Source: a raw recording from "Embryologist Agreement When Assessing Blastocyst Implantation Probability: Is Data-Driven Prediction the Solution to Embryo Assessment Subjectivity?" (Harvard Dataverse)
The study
Embryologists and a computer model graded videos of human IVF embryos for implantation probability, and three embryologists also gave morphology scores. The collection was made to compare such assessments. There are no treatment or control groups, and this embryo's grades and outcome are not given.

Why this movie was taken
It is one routine incubator recording of many, not chosen for any event. It shows one living human embryo in a round culture microwell (EmbryoScope-type incubator, inferred). Grey is label-free transmitted light at a single focal plane, so parts out of focus may be unclear; there is no fluorescent marker. The large ring is the wall of the well. 481 frames, about 15 min apart, run from 0.9 h to 120.9 h on the instrument's clock (zero inferred to be insemination); frame 100 = 25.5 h, 200 = 50.7 h, 300 = 75.6 h, 400 = 100.7 h. Frames were resampled from 692, shrunk, and not registered; corner labels are blanked. Later footage without an embryo was cut. Pixel size, insemination method and culture conditions are unknown; no stimulus is recorded. Abrupt whole-field jumps in position, focus or brightness are probably from the instrument or dish handling.

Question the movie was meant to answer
How does this embryo's appearance change over the recording, and when does each visible change happen?

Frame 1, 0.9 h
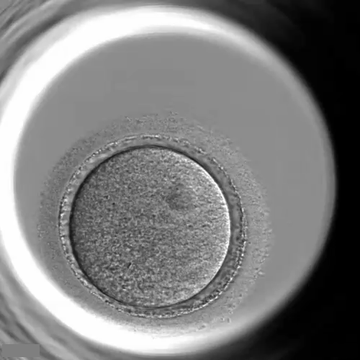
The system is a single human egg at the start of development, still one cell inside its zona pellucida, the glycoprotein coat that will hold the daughter cells together. Sperm entry normally triggers calcium oscillations that release the egg from metaphase II arrest. The egg then expels a second polar body, builds two pronuclei and enters mitosis at around a day. Early cleavages run largely on maternal RNA and protein; in human embryos, major genome activation comes around the four- to eight-cell stage, though low-level transcription starts at the one-cell stage [PMC8826644]. Compaction and a fluid-filled blastocyst follow by about day five. The recording tests when, and whether, this embryo passes each step.

At 0.9 h the egg is round and uncleaved, with evenly granular cytoplasm and no distinct pronuclei, as expected before nuclear envelopes re-form around the parental chromosomes. It nearly fills the space inside the coat, leaving only a thin perivitelline crescent, and no polar body is clear in this plane, so meiotic stage cannot be read. A vague darker patch near one side could be a local organelle cluster or an out-of-focus feature. The thick, finely granular band around the egg, with a beaded inner edge, is most simply the zona itself. No cumulus cells surround it, which this early favours sperm injection, though fertilization is not yet demonstrated.

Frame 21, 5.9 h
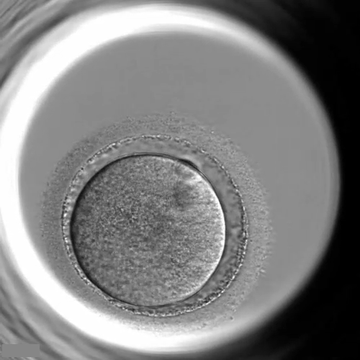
The egg now looks activated and is probably finishing meiosis II. Between about 2.6 and 3.4 h the single vague patch near one side becomes two neighbouring rounded features, one close to the egg surface. By 5.2–5.9 h a small, dark, lens-shaped body lies at the adjacent rim, under the zona. This fits extrusion of the second polar body, which discards one set of maternal chromatids by a very asymmetric division; the original patch, earlier read as perhaps an organelle cluster, may instead be the first polar body seen out of focus. A shifting first polar body or a fragment remains possible.

The egg's diameter falls gradually by about 5%, opening space toward the zona, mainly on the polar-body side. Eggs commonly contract after activation through cortical actomyosin and fluid loss. By 5.9 h the outer cytoplasm looks smoother than the granular centre, perhaps the start of organelles moving inward on microtubules. No pronuclei are visible, so normal two-parent fertilization is still unproven.

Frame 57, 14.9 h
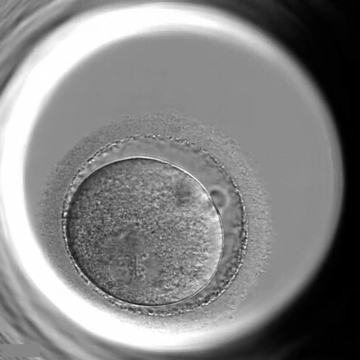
The egg is now a zygote at the pronuclear stage: two nuclear envelopes have formed, most simply around the maternal and paternal chromosomes, so fertilization is now well supported. A faint clearing appears by 8.9 h, and by 10.4 h two smooth, rounded pronuclei lie side by side, off-centre and away from the polar-body side. They stay together through 14.9 h. In other zygotes, sperm-derived microtubules and dynein draw the pronuclei together. Small dots inside them are nucleolar precursor bodies, and several line up along the shared border, as commonly happens when chromatin polarizes toward the partner nucleus. DNA replication is probably under way but cannot be seen.

A smoother patch beside the pair, clearer from 13.4 h, is probably organelle-poor cytoplasm; an out-of-focus third pronucleus cannot be excluded. The egg flattens on the polar-body side, and a round body stands clear there by 13.4–14.9 h, probably the second polar body rounding up or moving into focus. The older patch persists.

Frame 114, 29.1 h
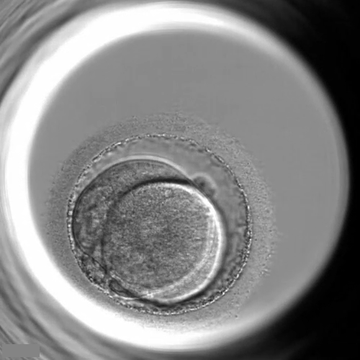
The zygote has completed its first mitosis and is now a two-cell embryo. The pronuclei stay in contact and shift toward the centre through 21.9 h, with nucleolar precursor bodies still gathered at their shared border. Only two are ever resolved, which weakens the earlier third-pronucleus possibility. Both vanish into evenly granular cytoplasm between 22.7 and 23.2 h: their envelopes have broken down, presumably under CDK1–cyclin B, freeing the chromosomes for spindle assembly, which is not visible here.

The cell is still single at 25.2 h, and by 25.4 h two rounded outlines overlap, so an actomyosin ring presumably splits it about 2–2.5 h after envelope breakdown. From 25.9 to 26.4 h the deeper cell's surface ruffles, fine threads stretch from it toward the zona, and small fragments, probably membrane-bound cytoplasm pinched off during cleavage, gather by the furrow away from the polar bodies. Some persist at 29.1 h. The sharper blastomere is about 80% of the egg's diameter, near that expected for half its volume, so the division looks roughly equal. The blastomeres round up and overlap; their nuclei are not clear.

A small vesicle or vacuole, distinct at 17.4–19.6 h, later shrinks or leaves focus. The polar-body material shifts and deforms around 21.9 h.

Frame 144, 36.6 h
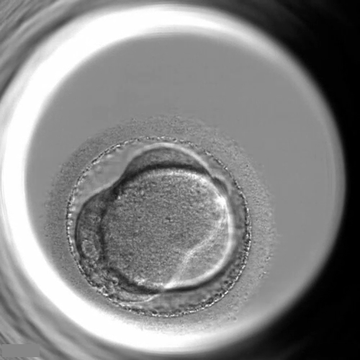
The embryo holds a two-cell interphase for most of this interval, then enters its second round of cleavage. From about 30.4 to 34.1 h the front blastomere has a faint, concentric central zone, probably its nucleus slightly out of focus with organelles around it. By 35.2 h that zone has given way to even granularity, which fits nuclear envelope breakdown on entry into mitosis, though a focus shift could do the same.

The rear blastomere keeps its smooth outline through 36.4 h, and at 36.6 h it is two lobes separated by a cleft, so its furrow passes within about 15 minutes. The bent line now crossing the front cell is probably the far edge of those daughters seen through it, although an early furrow in the front cell is possible. That makes probably three cells, about 11 h after first cleavage, a usual delay.

A small oval in one lobe could be a re-forming nucleus, vacuole or fragment. Fragments persist, and the polar body is pressed against the blastomeres.

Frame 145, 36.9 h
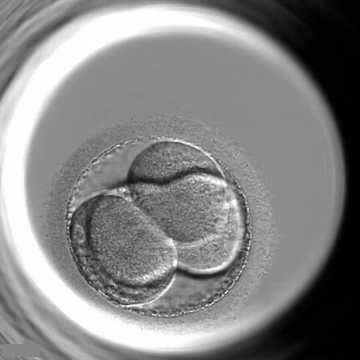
The front blastomere has now cleaved, so the embryo is probably at four cells, with two daughters in front and two behind. Within one roughly 15-minute interval the smooth, round cell becomes two broad lobes meeting along a nearly straight border, with notches at both ends. Such speed fits an actomyosin ring contracting after chromosome separation; the chromosomes and any remaining cytoplasmic bridge cannot be seen. The daughters look broadly similar in size, although overlap prevents a volume comparison.

This division strengthens the earlier reading that the front cell had entered mitosis. The new border crosses the cell in a different direction from the earlier bent line, so that line was more likely a rear daughter's edge than a furrow. The sister divisions fall in successive frames, at most about half an hour apart, so the two blastomeres are nearly synchronous.

One rear daughter now bulges as a fuller dome toward the zona, probably rounding and shifting as its neighbours divide. No re-formed nuclei are clear yet.

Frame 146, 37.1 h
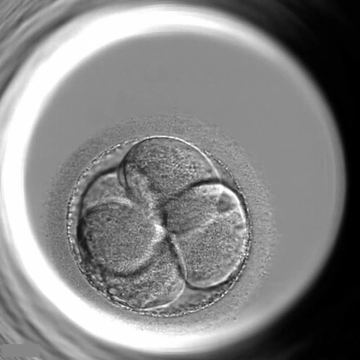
The blastomeres are rearranging right after cleavage, and the embryo still looks most like four cells. The two front daughters have pulled apart along much of their straight shared border, so that their outlines now converge near the embryo's centre. This is probably post-mitotic rounding and relaxation, as cortical actomyosin tension eases and the cells, still weakly adhesive at this stage, slide past one another within the zona. The separation supports the earlier reading of a completed furrow, though a fine cytoplasmic bridge could persist unseen.

The rear dome now shows as a much broader cell reaching toward the centre, and a smooth-edged lobe fills space that was open beside it. Exposure from behind the moving front cells explains this better than growth within about 15 minutes. Fine, nearly parallel lines beside the dome could be membrane folds or overlapping edges. The line across one front daughter was already present, so it is probably an underlying cell's edge, but a fifth cell cannot be excluded. Nuclei remain unclear.

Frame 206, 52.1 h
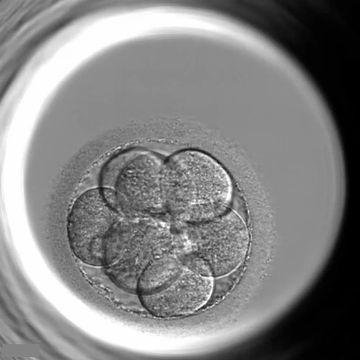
The embryo has moved through a four-cell interphase into its third round of cleavage. By 39.6 h the blastomeres have settled into four round, overlapping cells at different depths, close to a tetrahedral packing. They change little through 47.9 h, presumably while replicating DNA. With only four large cells resolved, the suspected fifth cell is now unlikely.

The cells then divide out of step. The one nearest the lower zona, where most fragments lie, pinches into two at about 48.2 h, the upper cell beside it follows by 48.4–48.9 h, and the large cell on the perivitelline side splits between 48.9 and 49.2 h. The fourth keeps its broad, smooth outline through 50.2 h and divides by 50.4 h. The embryo is then most simply at eight cells, though overlap prevents a firm count. The four-cell stage therefore lasted about 11 h, and the round took just over 2 h; it partitions existing cytoplasm without overall growth.

Fragments gathered at the centre by 39.6 h become less distinct; they may be hidden, dispersed or reabsorbed. Cell outlines remain round and separate, so compaction has not begun. Major genome activation is expected around this stage, but is not visible here.

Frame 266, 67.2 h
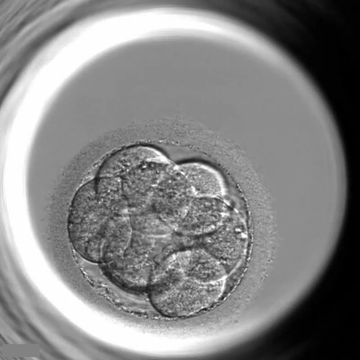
The embryo stays at roughly the eight-cell stage through this whole interval, with its blastomeres rearranging rather than clearly dividing. From 52.1 to 62.1 h the same large cells keep their round outlines and only shift against one another. Counted from the last third-round division at 50.4 h, the pause has now lasted nearly 17 h, longer than the four-cell stage, as is common in human embryos around major genome activation, though transcription is not visible here.

From about 64 h the cells move more, overlap further and largely fill the central gap. The crossing, lens-shaped profiles that sharpen by 67.2 h are mostly places where neighbouring cells overlap: the one near the zona was already present at 59 h, and the large cell beside the lower zona keeps its broad, smooth edge to the end. A division among cells hidden at another depth cannot be excluded, and some of the extra shape change may be cells preparing to divide.

Early E-cadherin-based adhesion could also flatten inner contacts, but outer cells still bulge separately, so compaction is not established. From 66.2 h a small dark, rounded body sits in the cleft between two outer cells and the zona, with brighter specks nearby, probably fragments or polar-body remains.

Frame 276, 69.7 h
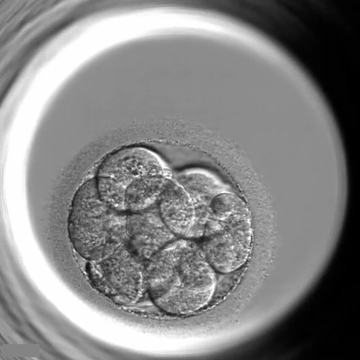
The embryo now visibly enters its fourth round of cleavage, with blastomeres dividing out of step. The large cell on the side near the lower zona loses its broad, smooth outline between 67.7 and 67.9 h, and smaller, separately bounded cells occupy that area by 68.4 h, most simply a division about 17 h after the eight-cell stage was reached. The broad central cell next to the upper blastomere changes more slowly: a smaller domed profile emerges at 68.4–68.9 h, and by 69.7 h two rounded cells sit where it was. The cells on the perivitelline side also change outline abruptly at 68.7 h. Roughly ten to twelve cells now seem likely, but overlap prevents a count.

The cells look rounder and dark clefts have reopened between them, so the earlier filling of the central gap was more likely rearrangement than adhesion. Mitotic rounding probably opposes junction flattening here, and compaction has not begun.

A smooth, rounded dark body shows through the cells beside the zona from 68.7 h and is sharply rimmed by 69.7 h. A similar body lay in the adjacent cleft from 66.2 to 67.2 h, so it is more likely a fragment or polar body against the cells than a new vacuole; a nucleus coming into focus remains possible.

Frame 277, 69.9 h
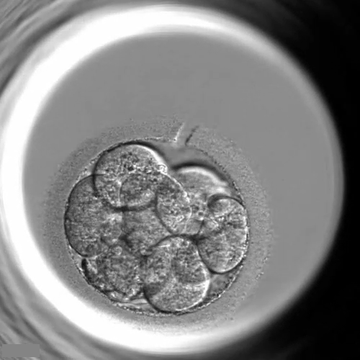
The zona pellucida now has an opening through it, a sudden change to the coat rather than a step in the embryo's own program. Two nearly parallel edges cross the coat where it was intact at 69.7 h, beside a wide perivitelline gap with no cell pressed against it. Natural hatching is unlikely: there is no blastocyst cavity to push outward, and enzymatic thinning would be unlikely to cut so narrow a channel within about 15 minutes. In the same interval the coat and cells shift together slightly within the well, the largest such displacement of the coat so far, as if the dish had been handled. Laser-assisted hatching, in which heat locally dissolves zona glycoproteins, is therefore the best guess, although no procedure is recorded; in a survey of fertility centres, laser was the main method and day 3 a common time [PMC9444829].

The blastomeres remain intact, with no obvious lysis, missing cell or clear new division. The sphere near the zona now looks flattened, and a neighbouring lower cell's edge is less smooth; shifting or refocusing could explain both. The opening could later provide an early exit for cells, but none enters it yet.

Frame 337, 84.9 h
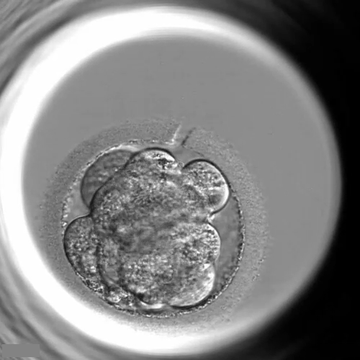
The embryo is compacting into a morula, though not every cell has joined. Through 72.4–74.9 h the blastomeres are still separately outlined and shifting, and some have probably divided. By 77.4 h borders within the group blur and outer contours flatten. Clefts remain at 79.9 h, but by 82.4 h most of the centre is one continuous granular mass. In other mammalian embryos, E-cadherin junctions and cortical actomyosin tension at the cell–medium surface draw cells together this way, beginning the polarity that separates trophectoderm from inner cells. The mass also pulls away from the zona, widening the perivitelline space on one side, as tighter packing would do.

Several rounded cells still bulge around the mass at 84.9 h, including a smoother one near the zona that stays clearly outlined. They may be late to compact, dividing or excluded; exclusion sometimes involves abnormal cells, but that is unproven here. The mass's free margin is more lobed than at 82.4 h, perhaps from mitotic rounding or partial relaxation. No cavity is evident, and no cell enters the persistent zona opening.

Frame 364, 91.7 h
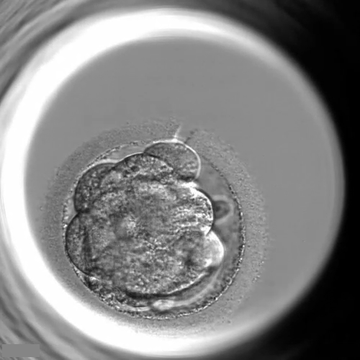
The embryo is still a morula, and its main mass is compacting further while a few cells remain at the edge or outside it. Between 85.9 and 88.4 h the rounded cell nearest the zona opening flattens against the mass. By 91.7 h the lower margin has become one smooth arc drawn away from the zona, consistent with renewed cortical actomyosin tension and junction spreading. This suggests the lobing at 84.9 h was partly temporary.

Integration is incomplete. By 89.4 h a smooth cell protrudes beside the opening, and at 90.4 h it is rounded and sharply outlined. It may be the previously flattened cell rounding up again, a daughter, or one moving out from behind. By 91.7 h it broadly contacts the mass again, without clearly entering the opening.

A small body with a dark centre appears in the perivitelline space from about 88.4 h, probably a fragment or polar-body remnant. A pale central spot by 90.4–91.7 h could be a nucleus, vacuole or tiny fluid pocket; cavitation is not established.

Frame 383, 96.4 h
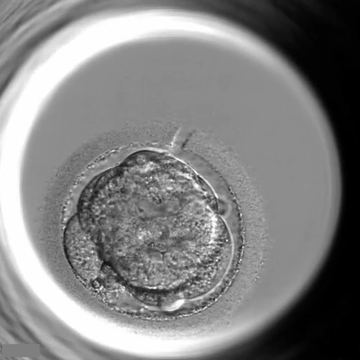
The morula is now sealing its surface, with outer cells flattening into a rim around a dense core. The cell beside the zona opening drops from a rounded bulge at 92.4–93.2 h to a low cap by 93.9 h. A smaller lobe shows beneath the cap at 95.7 h, and by 96.4 h that margin is nearly continuous, so lasting exclusion of this cell now looks unlikely. On the perivitelline side, the small rounded cell at 92.4 h loses its separate outline, while a broad granular crescent extends along the core from 93.2 h and narrows the gap to the zona. This is probably an outer cell spreading as junctions enlarge, although a cell from another depth could have moved into view.

Such flattening fits early trophectoderm formation, but fate cannot be seen. Integration remains incomplete: a cell bulges from the opposite lower side by 96.4 h, having moved, rounded up or divided. Central pale patches and a short curved line may be tiny fluid spaces or cell borders; no expanding cavity is established, and no cell enters the opening.

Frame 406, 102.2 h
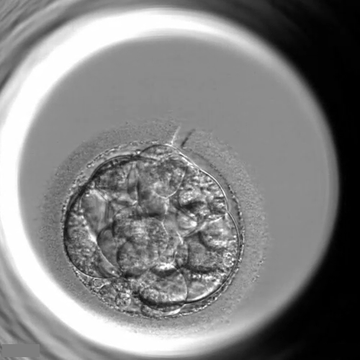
The embryo is probably beginning cavitation, the step from morula to blastocyst. A pale angular gap opens at the centre by 97.4 h. Cell borders then sharpen, and from 99.4 to 101.2 h smooth, clear spaces and clefts spread between rounded inner cells. By 102.2 h several pockets are present, some beneath the outer layer, but no single dominant cavity. This strengthens the earlier guess that the pale patches were fluid.

In mouse embryos, Na⁺/K⁺-ATPase and aquaporins drive fluid inward behind tight junctions, and many small lumens later merge into one; similar transport probably acts here. Decompaction could also open clefts, but the lobed margin at 99.4 h becomes smoother and the embryo fills more of the zona, favouring retained fluid. Some clear compartments may instead be vacuoles, and a focus change could sharpen borders.

Vesicular fragments remain outside the cell mass. A cell now lies against the inner mouth of the zona opening, without clearly entering.

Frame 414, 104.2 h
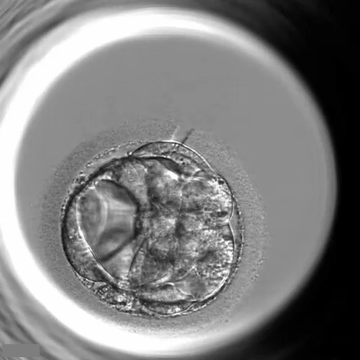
The embryo has become an early blastocyst: one fluid space now dominates, which makes cavitation much firmer than at 102.2 h. Until 103.7 h at least two pockets grow together, one beneath the outer layer on one flank and another under the cap cell at the zona opening. Within the single interval between 103.7 and 103.9 h the pocket under the cap disappears and cells pack into its place, while the lateral cavity widens from roughly a quarter to a third of the embryo's width. This looks like lumen coarsening; in models based on early embryos, small lumens empty into larger ones along pressure differences [PMC8445475]. A leak to the outside is also possible, since the margin opposite the cavity becomes notched and draws slightly from the zona, and some cells may have shifted out of plane.

Thin outer cells line the cavity as early trophectoderm would, with the other cells massed opposite; which are inner cell mass is unclear. Lines crossing the cavity may be remaining partitions or cell edges at another depth. The cap cell broadens beneath the opening without clearly entering.

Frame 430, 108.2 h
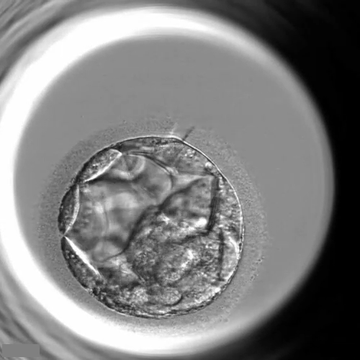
The embryo is now an expanding blastocyst, its net fluid gain clear despite an early setback. The cavity first shrinks from 104.2 to about 105.4 h and stays small at 105.7 h, as the cells lining it thicken. This could be a small leak, actomyosin contraction or fluid moving elsewhere, since a second pocket opens among the lower cells. Between 105.7 and 105.9 h, within one interval, the main cavity rebounds to more than its former extent and takes in the space beneath the neighbouring outer cells. The lower pocket is no longer distinct by 106.9 h, perhaps having drained into the main one, and the cavity then spreads toward the zona opening, reaching roughly half the embryo's width by 108.2 h.

The outer cells on the cavity side now form a chain of lens-shaped profiles meeting at narrow contacts, as expected of trophectoderm sealed by tight junctions. The remaining cells gather opposite the cavity into a granular mass that probably includes the inner cell mass, although trophectoderm overlaps it. Straight-edged clefts beside that mass may be cell borders or residual fluid spaces.

A notch on the mass side at 106.9 h smooths out, and the embryo fills the zona. The cap cell has flattened into the outer layer beneath the opening, without herniating.

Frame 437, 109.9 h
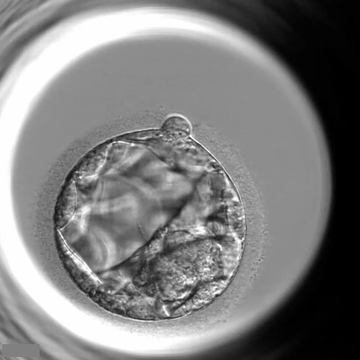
The blastocyst has begun hatching, pushing outer cell material into the existing zona opening. A low swelling shows there by 108.4–108.9 h, becomes a clear dome by 109.4 h and rounds into a larger knob by 109.9 h, nearly through the coat and apparently forcing the channel wider. The knob has a granular base continuous with the embryo, so it is probably one or a few trophectoderm cells, perhaps including the former cap cell, although a cell bleb is possible.

Rising cavity pressure is the likely driver: the embryo's diameter grows by roughly 4–5%, mostly after 108.9 h, while fluid pumping probably continues. Before that, at 108.4–108.9 h, lining cells bulge into the cavity and the granular mass protrudes, without an obvious drop in diameter. By 109.4 h the mass's cavity-facing border is flattened and stretched, favouring renewed inflation.

The sharp cleft beside the mass is also lost, through drainage or rearrangement. The compact granular group beneath that border is the best inner cell mass candidate, unproven without lineage markers.

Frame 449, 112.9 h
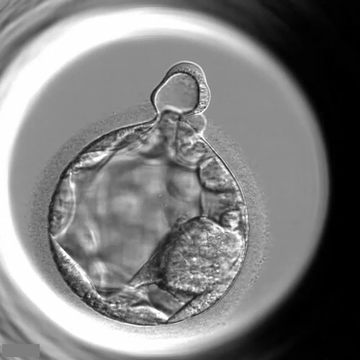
The blastocyst is hatching through the zona opening, advancing with partial retreats. The knob grows steadily from 109.9 to 110.9 h, and by 111.2–111.4 h it holds a clear fluid space under a granular cap. This favours trophectoderm bulging out around fluid over a simple bleb. Between 111.4 and 111.7 h, within one interval, the hernia collapses to a small cap and a rounded cell sits inside the neck, while the main body narrows by only about 1%. Local actomyosin contraction, return of fluid to the main cavity or a small leak could each explain this. The hernia refills by 112.4 h and gains a small side lobe, then slackens slightly again between 112.7 and 112.9 h. By 112.9 h cells crowd the neck and a border crosses its base, so the outer lumen may be partly cut off from the main cavity, although overlap could mimic this.

The main cavity also widens, with the body about 5% broader overall, probably from continued ion-driven fluid uptake. The granular group becomes a compact, rounded mass projecting into the cavity, linked to the wall by a stretched strand, which strengthens its identification as inner cell mass. It remains inside the zona.

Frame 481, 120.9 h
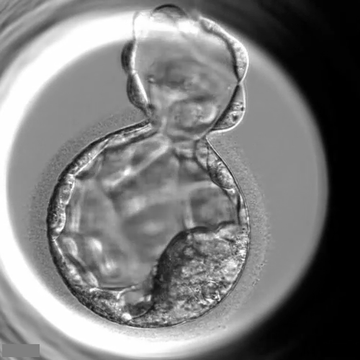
The blastocyst is now well into hatching, but it has not left the zona by the end of the recording. Outward growth comes in steps. From 112.9 to about 116.7 h the main hernia hovers near one size while its side lobe enlarges only slowly. Between 116.7 and 117.2 h the side lobe swells abruptly into a second sac of similar width, the two become one by 117.9–118.2 h, and that sac keeps expanding to roughly twice the earlier diameter, while the body inside the zona barely widens. Fluid entering through a neck that suddenly opens would explain the step, with trophectoderm probably pumping throughout and the stiff coat directing expansion outward. By 120.9 h several thin, lens-shaped cells ring the sac. A cell seen in the neck at 119.2–119.7 h lies outside by 119.9 h, so some trophectoderm is probably passing through; stretching or division could add more. A closed-off lumen now looks less likely, although faint lines still cross the neck.

The probable inner cell mass rounds up into a tall, steep-faced mound at 116.9–117.7 h, with clear blisters on its surface, as the second sac inflates, then flattens by 118.7 h. It has lost its stretched strand by 119.7 h and ends broadly spread on the wall with a steep, uneven face. Changing tension or adhesion could reshape it; hypoblast formation cannot be judged without markers. The mass remains inside the zona, opposite the exit.

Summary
A human zygote divides a fixed cytoplasmic supply into smaller cells, joins them into an epithelium, then uses that epithelium to build a fluid-filled blastocyst. Two pronuclei were clear by 10.4 h and gone by 23.2 h, and two cells were present by 25.4–25.9 h. The embryo reached probably four cells by 36.9 h and about eight by 50.4 h. A long pause of about 17 h followed, then out-of-step divisions from 67.9 h. An opening appeared abruptly in the zona at 69.9 h. Cell borders blurred from 77.4 h as compaction began, presumably through E-cadherin adhesion and cortical tension, and late cells flattened in by 96.4 h. Fluid pockets spread from 97.4 h, and one cavity dominated by 103.9 h, probably filled by ion-driven water transport. After a brief shrinkage, the cavity expanded and pushed trophectoderm into the opening from 108.4–108.9 h. At 120.9 h a large sac lay outside, while the probable inner cell mass remained inside.

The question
The movie answers this partly, and well for the main sequence: one cell (0.9 h), pronuclei (10.4–22.7 h), two cells (25.4–25.9 h), probably four (36.9 h), about eight (50.4 h), a fourth round of division (from 67.9 h), compaction (77.4–96.4 h), cavitation (97.4–103.9 h), expansion (105.9–108.2 h) and hatching (from 108.4–108.9 h to the end at 120.9 h). Pronuclear loss is timed within about half an hour, and the early furrows and zona opening within about 15–30 minutes. Cell counts beyond eight and the start of compaction and cavitation are less certain because cells overlap in one focal plane. Hatching was unfinished. The movie cannot show ploidy, lineage or implantation potential.

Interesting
1. The zona opened within one interval at 69.9 h, as the whole embryo shifted slightly in its well, and hatching used that site while the coat elsewhere had thinned by only about a quarter. The opening probably let the embryo escape before extensive zona thinning. I am confident of the shared site; a laser origin is likely. Laboratory records and comparison with unopened embryos would test this.

2. The cavity shrank from 104.2 h to about 105.4–105.7 h and rebounded by 105.9 h, and the hernia collapsed between 111.4 and 111.7 h before refilling by 112.4 h. A second hernia lobe then inflated abruptly at 116.7–117.2 h. These could reflect leakage, contraction or fluid moving between compartments. The apparent size changes are moderately certain, their cause is not. Volumetric imaging with a fluid tracer, and actomyosin inhibition in donated research embryos or mouse embryos, could separate these.

3. A cell near the opening alternated between bulging and flattening (85.9–93.9 h) and probably joined the outer layer. Late compaction may rescue cells that seem excluded, but identity across frames is uncertain. Three-dimensional membrane and nuclear tracking, followed by single-cell ploidy and lineage analysis, would test this.

